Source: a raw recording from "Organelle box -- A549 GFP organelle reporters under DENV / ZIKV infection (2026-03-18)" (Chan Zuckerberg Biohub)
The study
Live A549 human lung adenocarcinoma cells, each well carrying one GFP-tagged organelle marker, were imaged in 3D every 6 h on a spinning-disk confocal. There were two uninfected wells, one with Dengue virus and one with Zika virus. Filming began a few hours after virus was added to the infected wells; no dose is given.

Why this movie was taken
It is one uninfected control field (well A1) of the MAP4 set, which has 18 control, 9 Dengue and 9 Zika fields. It was not chosen for what it shows and may be uneventful. Left: GFP-tagged MAP4, a microtubule marker, as a maximum projection that may not span the cells' whole depth; gamma 0.7, and the brightest parts can saturate. Right: label-free phase, one plane, reconstructed from brightfield. Nuclei and membranes have no label of their own here. Four frames, at 0, 6, 12 and 18 h after the first; 0.353 µm per pixel. Cells can move, divide or detach unseen between frames. Bleaching, drift and focus were not corrected. Fields of one well may overlap and are not independent replicates.

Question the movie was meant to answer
Without virus, what do the cells' number, shape, position and MAP4 signal do over 18 h, as a baseline for the infected wells?

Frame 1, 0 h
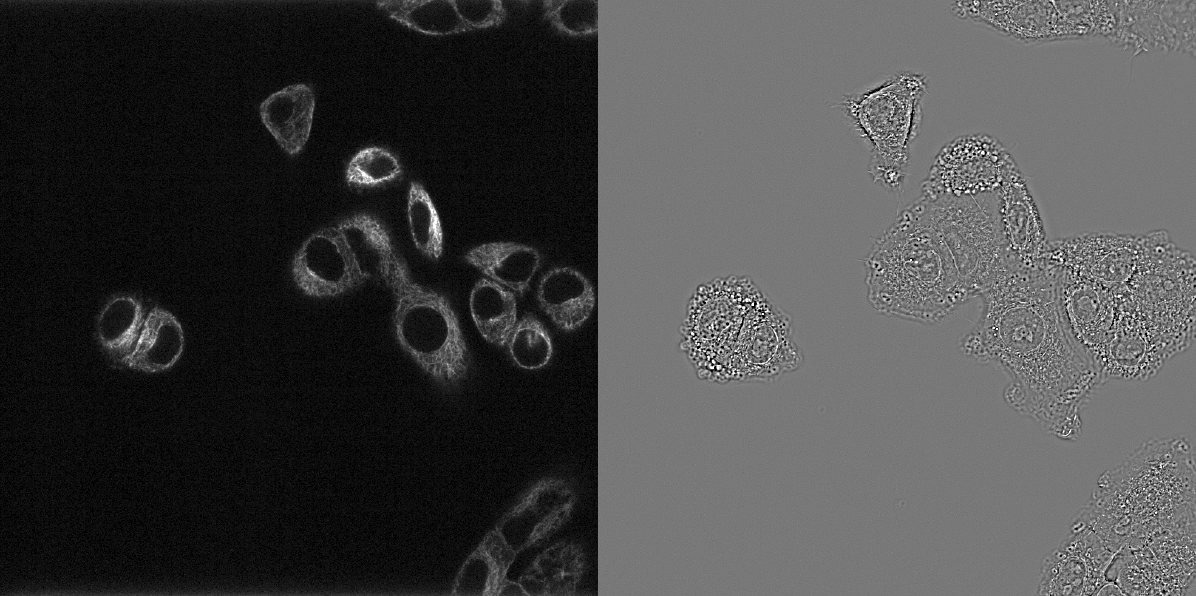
These A549 cells, an epithelial line from lung adenocarcinoma, are in interphase, living as small islands with plenty of open substrate. Each is supported by a microtubule network, reported here by MAP4, which binds along the microtubule lattice and, from other work, stabilises it. Microtubules give tracks to organelle traffic, help hold cell shape and, at division, are rebuilt into a spindle. Flaviviruses are known to remodel perinuclear membranes and cytoskeleton, so this uninfected field asks how much cells divide, move and change MAP4 on their own.

At this moment MAP4 decorates fine filaments that crowd around the nuclei and leave them as dark ovals, as expected of a cytoplasmic protein with the nuclear envelope intact. Several cells pile the network on one side of the nucleus, probably around the centrosome and Golgi, neither of which is labelled. I see no spindle or rounded mitotic cell. Two narrow or compact cells in the central island are brightest, through higher expression or thicker, denser arrays. Phase shows cytoplasm reaching well beyond the MAP4 signal, so the thin margins are probably under-sampled by the projection. One angular cell sits alone with spiky edges, perhaps retracting or migrating; a tight pair lies apart, possibly sisters.

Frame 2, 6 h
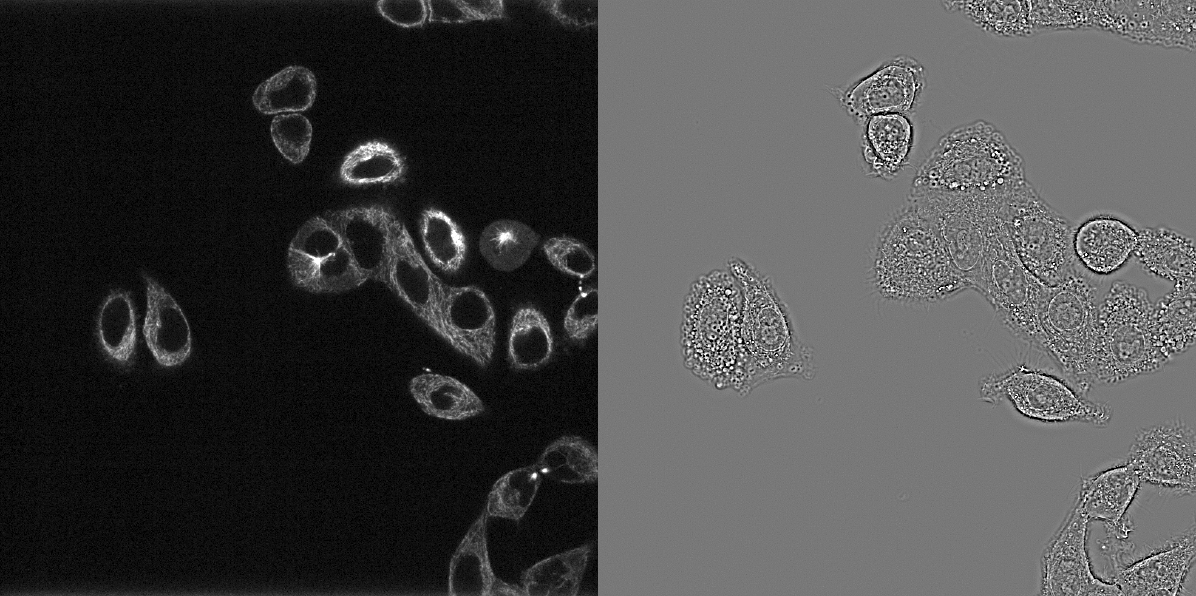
Cells are passing through division, taking down the interphase microtubule array and rebuilding it for mitosis and cytokinesis. One cell in the central island has rounded up, and its MAP4 is diffuse apart from a compact bright aster with no dark nucleus. It is probably in prometaphase, with a spindle that is monopolar or seen nearly end-on. In other cells, CDK1 phosphorylation weakens MAP4's grip on microtubules, which could add to the haze.

Two neighbours in the lower island are joined by paired bright spots, as expected of a midbody's antiparallel bundles late in cytokinesis, and a gap of bare substrate has opened beside them. A beaded thread links another pair at the field's edge. Two small cells replace the lone angular one, most likely its daughters since open substrate surrounds them.

In the central island, one cell's MAP4 bundles converge between two nuclear outlines or lobes: perhaps a strong centrosomal array, though its stage is unclear. The tight pair has elongated and loosened. A spindle-shaped cell lies below the island, with a bright MAP4 speck and a fainter one just outside its edge and fine fibres fanning toward the island. The specks look like a midbody remnant, so it is probably another new daughter still respreading, though its sister is not identified.

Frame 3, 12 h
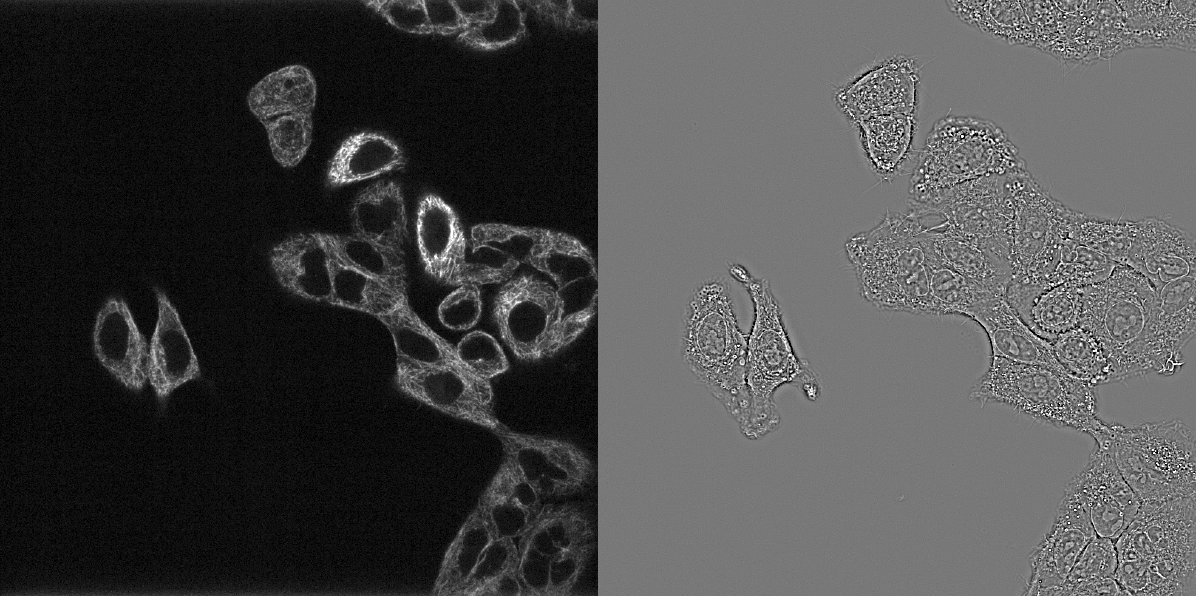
The cells seen dividing have left mitosis and rebuilt interphase microtubule arrays, while the islands spread, close the lower gap and merge. Cells now cover about 36% of the field, up from 30%, and MAP4 is detected over about 62% of that area, up from 51%. Flattening probably brings more cytoplasm into the imaged depth, though a focus change or rising MAP4-GFP could add to it. The rounded cell with the aster is gone, and flattened cells with MAP4 filaments around dark nuclei occupy its place. Some are probably its daughters, though the division went unseen. The paired bright spots and the beaded thread have also gone, as expected if cytokinesis was completed. Two small, compact cells with thin MAP4 rims now sit side by side in the island, perhaps recent sisters still respreading; one has a bright perinuclear focus, possibly its centrosome.

Not every nucleus is simple. One lower-island cell holds a cluster of nuclei or lobes split by MAP4 strands around a bright focus, suggesting multinucleation without virus. The cell whose bundles converged between two nuclear outlines no longer shows that focus; several nuclei lie there, one notched, so division and binucleation both remain possible. In the upper pair, MAP4 now veils the once-dark nuclei.

The spindle-shaped cell has probably joined the island, which a tapered MAP4-rich process now bridges to the lower one. The separate pair is splaying apart, one partner drawn out between tethered tips. The two brightest cells remain brightest, favouring a lasting difference in expression.

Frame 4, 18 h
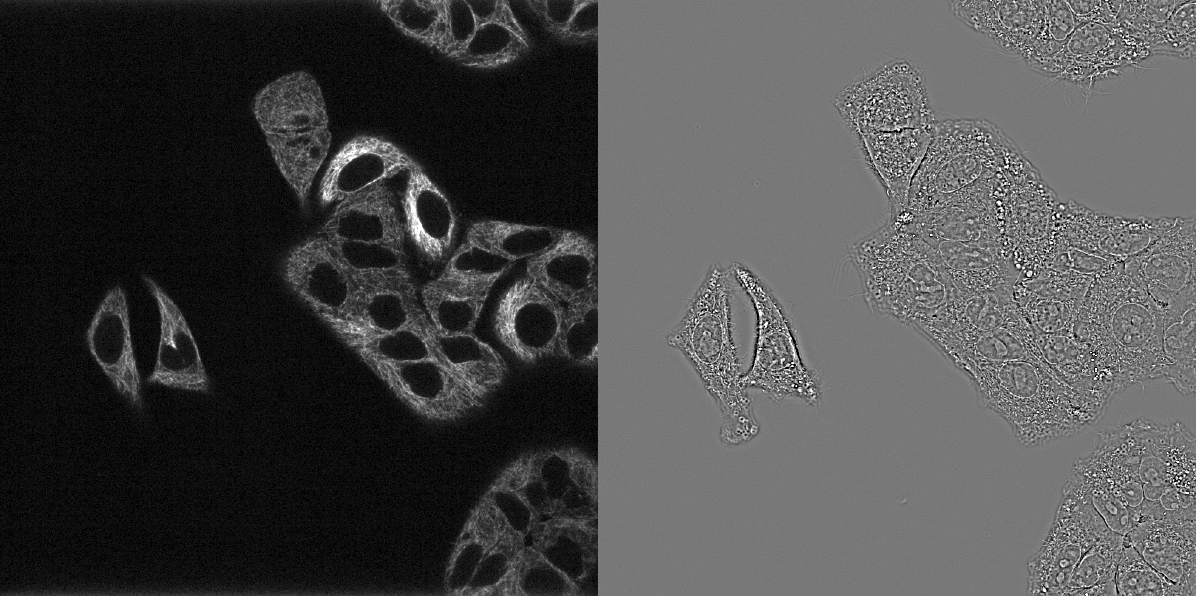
The cells stay in interphase and fill out the central island into a cohesive sheet, with no spindle or rounded mitotic cell in this frame. The two small, compact cells have flattened, and filaments now fill their once thin MAP4 rims; this fits sisters respreading after division, though no division was seen. The bay in the island's free edge has filled, and MAP4 bundles run along the straighter margin.

The process bridging to the lower island has gone, so the islands' merging at 12 h was temporary here. Neither group shrank as they parted: the central island's outline grew by roughly a tenth and the lower island's stayed about the same. The bridging cell therefore probably let go and redistributed into its own island, drawn by adhesion to its neighbours, rather than each whole group pulling itself in; no marker reports adhesion or tension.

Meanwhile the upper pair has sent a tapered tip to the central island, its nuclei still veiled by MAP4. The two brightest cells, still brightest and already touching in phase at 0 h, now have MAP4 arrays that meet at the rim. In the lower island, one cell region holds several small round nuclei close together, so clustered nuclei persist there. The separate pair is narrower and more angular, touching only near its base; one partner shows a bright MAP4 focus beside its nucleus, possibly a centrosome.

As a baseline, uninfected cells divide, regroup and reshape MAP4 arrays without virus.

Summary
A549 cells carry an interphase microtubule network that supports organelle traffic and cell shape, and they rebuild it to divide. MAP4 reports that network. At 0 h, every clearly visible cell was in interphase, with filaments around dark nuclei. By 6 h, one rounded cell held a compact aster, probably in prometaphase. Paired bright spots and a beaded thread joined other cells, as expected of late cytokinesis; two small cells stood where one angular cell had been, and a spindle-shaped cell lay beside a probable midbody remnant. By 12 h, these mitotic structures had gone and interphase arrays filled the islands, so the cells probably completed division between frames. A process briefly bridged the central and lower islands. By 18 h that bridge had gone, without either island shrinking, and the central island had filled the bay in its edge, while the upper pair reached it. The separate pair changed from a compact doublet into two elongated, angular cells but stayed nearby. The two brightest cells remained brightest throughout.

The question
The movie answers partly. Cell number rose, from roughly 17 visible nuclei at 0 h to about 30 at 18 h. These are rough counts by eye: cells cross the field's edge, one or more lower-island cells have clustered nuclei, and dim or overlapping nuclei are easily missed, so no doubling time follows. The 6 h frame gives the best evidence of division, although no division was followed through. Cells spread, from about 29% to 39% of the field, elongated and packed into islands; groups shifted modestly and one bridge came and went (12 to 18 h). MAP4 stayed filamentous in interphase, but its signal did not stay constant: total field signal about doubled, and signal per cell-covered area rose by about half, mostly by 12 h, as MAP4 was detected over about 60% of the cell area instead of 45%. Three other control fields, from both wells, also rose, so a rise alone is not a viral effect. Spreading into the imaged depth, focus and expression cannot be separated here. The two brightest cells kept their lead, but saturation hides how large it is, and lower ranks shifted as the separate pair dimmed. One field cannot define normal variation or show a viral effect.

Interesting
1. Refractile granules do not change together. From 0 to 18 h, bright granule area fell by about half in one partner of the separate pair and by nearly two-thirds in the upper bright cell, but did not fall in the other partner and rose around the second bright cell. Cells may differ in lipid-droplet or vesicle turnover; general clearing after plating is not supported. Confidence is low, because flattening and focus alter single-plane phase. Lipid-droplet and lysosome dyes with phase z-stacks would test it; dengue capsid protein uses lipid droplets (PMC2760139), so this baseline matters.

2. The two brightest cells touched at 0 h and showed no visible division. They could be sisters inheriting high expression, and excess MAP4 might slow division. The persistent brightness is clear; kinship and slowing are guesses. Frequent lineage imaging, with division time compared against GFP level, would test both.

3. In the upper pair, nuclei dark at 6 h are covered by MAP4 haze at 12 and 18 h, while other nuclei stay dark. Microtubules may arch over the nuclei, or MAP4 distribution may have changed. The appearance is clear but its cause is not, since projection depth could produce it. A nuclear dye with full z-stacks would distinguish these.

4. Lower-island cells show clustered or lobed nuclei at 12 and 18 h, with a MAP4 focus among them at 12 h. Failed cytokinesis or microtubules indenting one nucleus could explain this; the clustering is fairly clear, its origin unknown. A nuclear dye and frequent imaging would test it, and infected wells should not be scored for it without this control.

